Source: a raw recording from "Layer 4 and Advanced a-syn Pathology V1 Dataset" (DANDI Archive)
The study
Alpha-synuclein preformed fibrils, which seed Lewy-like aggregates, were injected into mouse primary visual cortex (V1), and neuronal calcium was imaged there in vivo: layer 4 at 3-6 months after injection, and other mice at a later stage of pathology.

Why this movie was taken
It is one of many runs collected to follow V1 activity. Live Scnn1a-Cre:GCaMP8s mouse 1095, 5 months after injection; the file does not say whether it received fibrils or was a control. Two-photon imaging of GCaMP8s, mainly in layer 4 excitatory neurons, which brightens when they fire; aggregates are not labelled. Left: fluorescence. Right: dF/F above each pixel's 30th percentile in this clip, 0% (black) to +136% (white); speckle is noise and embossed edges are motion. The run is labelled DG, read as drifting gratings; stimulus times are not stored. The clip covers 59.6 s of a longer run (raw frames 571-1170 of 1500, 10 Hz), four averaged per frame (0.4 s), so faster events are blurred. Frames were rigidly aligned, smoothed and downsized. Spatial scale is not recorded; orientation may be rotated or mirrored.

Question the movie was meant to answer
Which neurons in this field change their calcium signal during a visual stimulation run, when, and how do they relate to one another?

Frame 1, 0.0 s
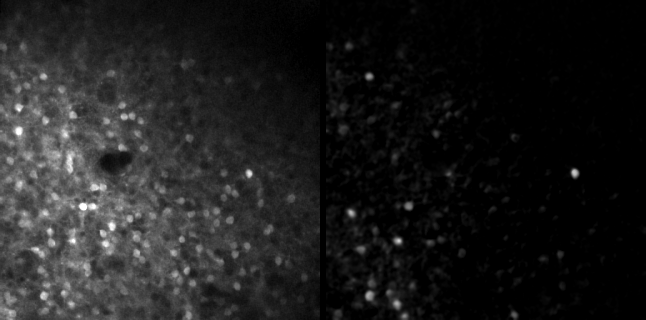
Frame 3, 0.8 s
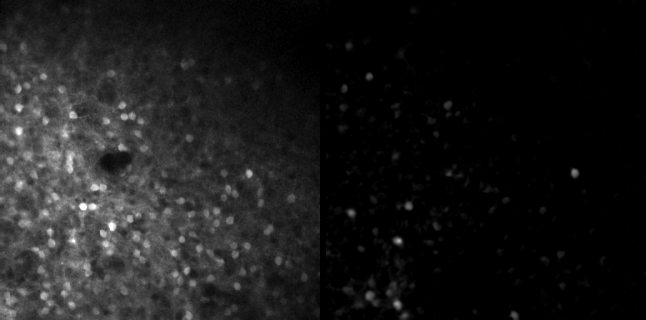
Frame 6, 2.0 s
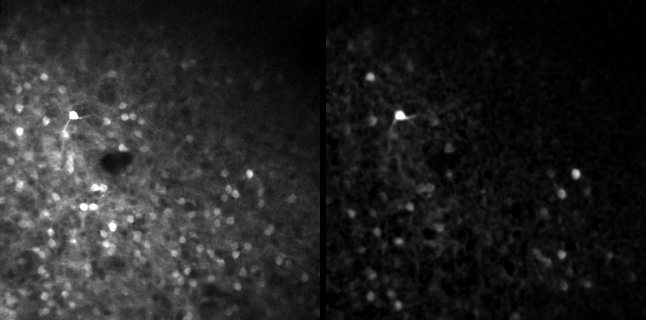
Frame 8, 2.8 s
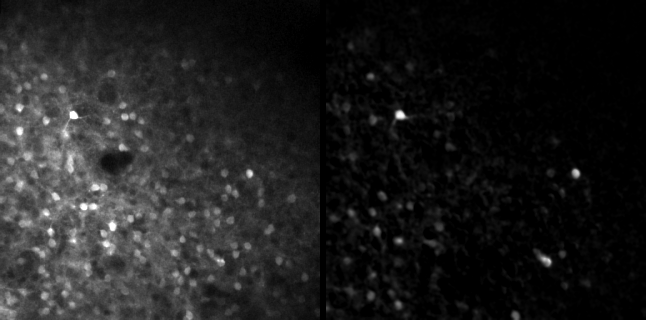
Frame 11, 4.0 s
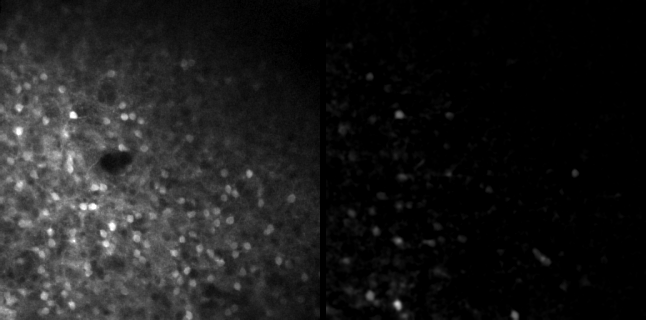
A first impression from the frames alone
Part of the starting ensemble seems to reappear together about 45-50 s later. At 0.0-0.8 s the isolated neuron, the first cell of the bright pair, a low dense-region soma and an upper dense-region soma are all above baseline. Somata at matching positions are active together again at about 47-51 s, after different cells dominated 20-39 s. The notes describe turnover but not a return. Inference: an ordered stimulus list wrapping round, a shared preferred stimulus, or a recurring spontaneous ensemble could do this. A slow focal excursion that later reversed could mimic it. The return is incomplete: the neuron above the vessel, active from 1.2 s, does not return by 59.6 s. Positions were matched by eye on sampled frames.

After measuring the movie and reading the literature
Four V1 neurons return, but loosely, perhaps by chance
Four brain cells that glow at the start of a one-minute clip glow again about 45 seconds later, but only 6 of the 17 starting cells come back, one after another, an overlap that long-lasting activity could produce by chance.

The return cannot be separated from chance overlap by counting cells. Of 17 cells active at the start, 6 are active at 47-51 s, with 2.6 expected. When each cell's long-lasting activity is kept and only its timing is shuffled, that count is unremarkable (p 0.14), and so it is in 19 of 24 settings. A whole-pattern comparison does exceed shuffling (r 0.16, p 0.0015), less securely without the four named cells (r 0.11, p 0.007 or 0.09 by test). The tests disagree, and cells and windows were chosen after looking.

The sighting itself is sound. All four named neurons are bright in the first three seconds, near baseline on average at 20-40 s, and bright at 47-51 s. They are the same somata, visible dimly in between. Changes of 28-141%, mostly confined to the soma, are too large for focus drift, since quiet somata vary by about 2.5%.

They do not behave as one unit. The isolated cell peaks five more times between 6 and 27 s. Late rises are staggered from 43.6 to 46.8 s; two cells then stay on and two respond briefly. Without slow changes, four of six pairs correlate at only 0.03-0.10, though two remain at 0.35 and 0.48.

The field pulses every 4 s here and in some other grating runs, probably the stimulus cycle (inferred). The pulse is a similar fraction of brightness everywhere, so a light contribution is not excluded. All ten isolated-cell peaks fall in one part of that cycle. Twelve gratings would wrap at 48 s, but cycle-locked patterns show no similarity there (z 0.8), while weak injected replay gives z 5.5. Only three cycles overlap. A shared stimulus in random order is untested because stimulus times are missing.

Movement and blur at 39-43 s precede the returns. Quiet somata and texture also revert slightly, so focus may add to the weak pattern similarity; regression could not decide this. A brain-state change is possible but untested, and cell changes across 40 s are only slightly more numerous than at other times.

None of five other movies shows a clear return; the closest is the same mouse's spontaneous run, 4 of 10 cells, p 0.11. The nearest paper opened, PMC8376248, already reports recurring V1 ensembles with many repeats. What would be new, a layer 4 recurrence within a minute, rests on one event in an arbitrary excerpt. With injection status unknown, it says nothing about synuclein. The full 1500 frames with stimulus and running records would settle it.

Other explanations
1. Ordered stimulus list wrapping at 48 s (5%). Lag-48-s cycle-locked similarity r -0.033, z 0.8; injected replay at weight 0.3 gives z 5.5, so this test can detect one. No 4-s multiple from 16 to 56 s exceeds z 1.2 here. Only 3 of 15 cycles overlap at that lag. Other runs gave isolated peaks at different lags (other6 32 s, z 3.2; other5 20 s, z 3.0), uncorrected for many lags.
2. Shared preferred stimulus recurring in random order (12%). For: isolated and upper cells are brief and timed to the cycle. Against: pair and low cell stay on 13-16 s, several cycles. Needs stimulus times; cannot be run.
3. Partial focus return (10% as main cause of the population similarity; under 5% for the four cells). For: 79 quiet somata shift similarly in both windows (r 0.30 versus -0.49 and -0.72 with the middle; demeaning biases these negative), as does background texture (0.08 versus -0.18 and -0.24). Against for the four: quiet somata move about 2.5% SD, the named cells 28-141%. Regression tests conflict: one texture component gave -0.011 alone but 0.42 with frame shifts added; frame shifts alone gave 0.41; three components gave -0.21; placebos span about -0.38 to 0.47. Focus is not settled; a reference stack is missing.
4. Genuine recurring internal ensemble (8%). For: pattern test, quiet gap. Against: staggered onsets, weak fast correlations, one recurrence.

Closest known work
Nearest: PMC8376248 (passages opened): awake mouse V1 layer 2/3 ensembles re-activate in spontaneous and grating sessions, tested against circular shifts. Same: groups of V1 cells becoming active again. Differs: layer 2/3, many recurrences, days to weeks. What is left as new here is one possible layer 4 recurrence within a minute, which is not established.
PMC11015011 (passages opened): V1 ensembles with activated and simultaneously inactivated cells; resembles the vessel-side cell being off late, but is stimulus-tied and faster.
PMC5030095 (passages opened): layer 4 V1 neurons have locomotion responses like layer 2/3; makes a state change plausible, behaviour not recorded here.
PMC8643497 (passages opened): fibril-seeded mice show raised activity and whisking-associated synchrony in somatosensory layer 2/3; no recurrence result, and injection status here is unknown.
PMC7318612 (abstract only): axial motion artefacts and their correction.

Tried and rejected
Lag-48-s replay with injected positive control: not seen in this clip. Texture and shift regression as focus correction: contradictory and no different from placebo. All-pairs off-diagonal test of a check: null inflated by wrapping, which makes clip ends adjacent, so its p values near 1 are not used. Large reshuffle at 40 s: only slightly above other times. Screen-light leak as the 4-s source: not excluded; vessel, dark corner and dense tissue modulate in the same phase by 11, 5 and 48 raw units, about 5-8% of each local mean, so the field rhythm cannot be called purely neuronal; named cells far exceed it.
Processing: rigid alignment, 0.5 px smoothing and four-frame averaging cannot create changes in single somata over seconds, but averaging hides order within 0.4 s. The 30th-percentile baseline defines mid-clip as near zero for cells active at both ends; the raw left panel still shows the change. Display clipping flattens the pair and low plateaus. The excerpt is decisive: it starts at raw frame 571 of 1500, so the "starting ensemble" is an arbitrary moment, and only one recurrence fits. A check failed on an import.

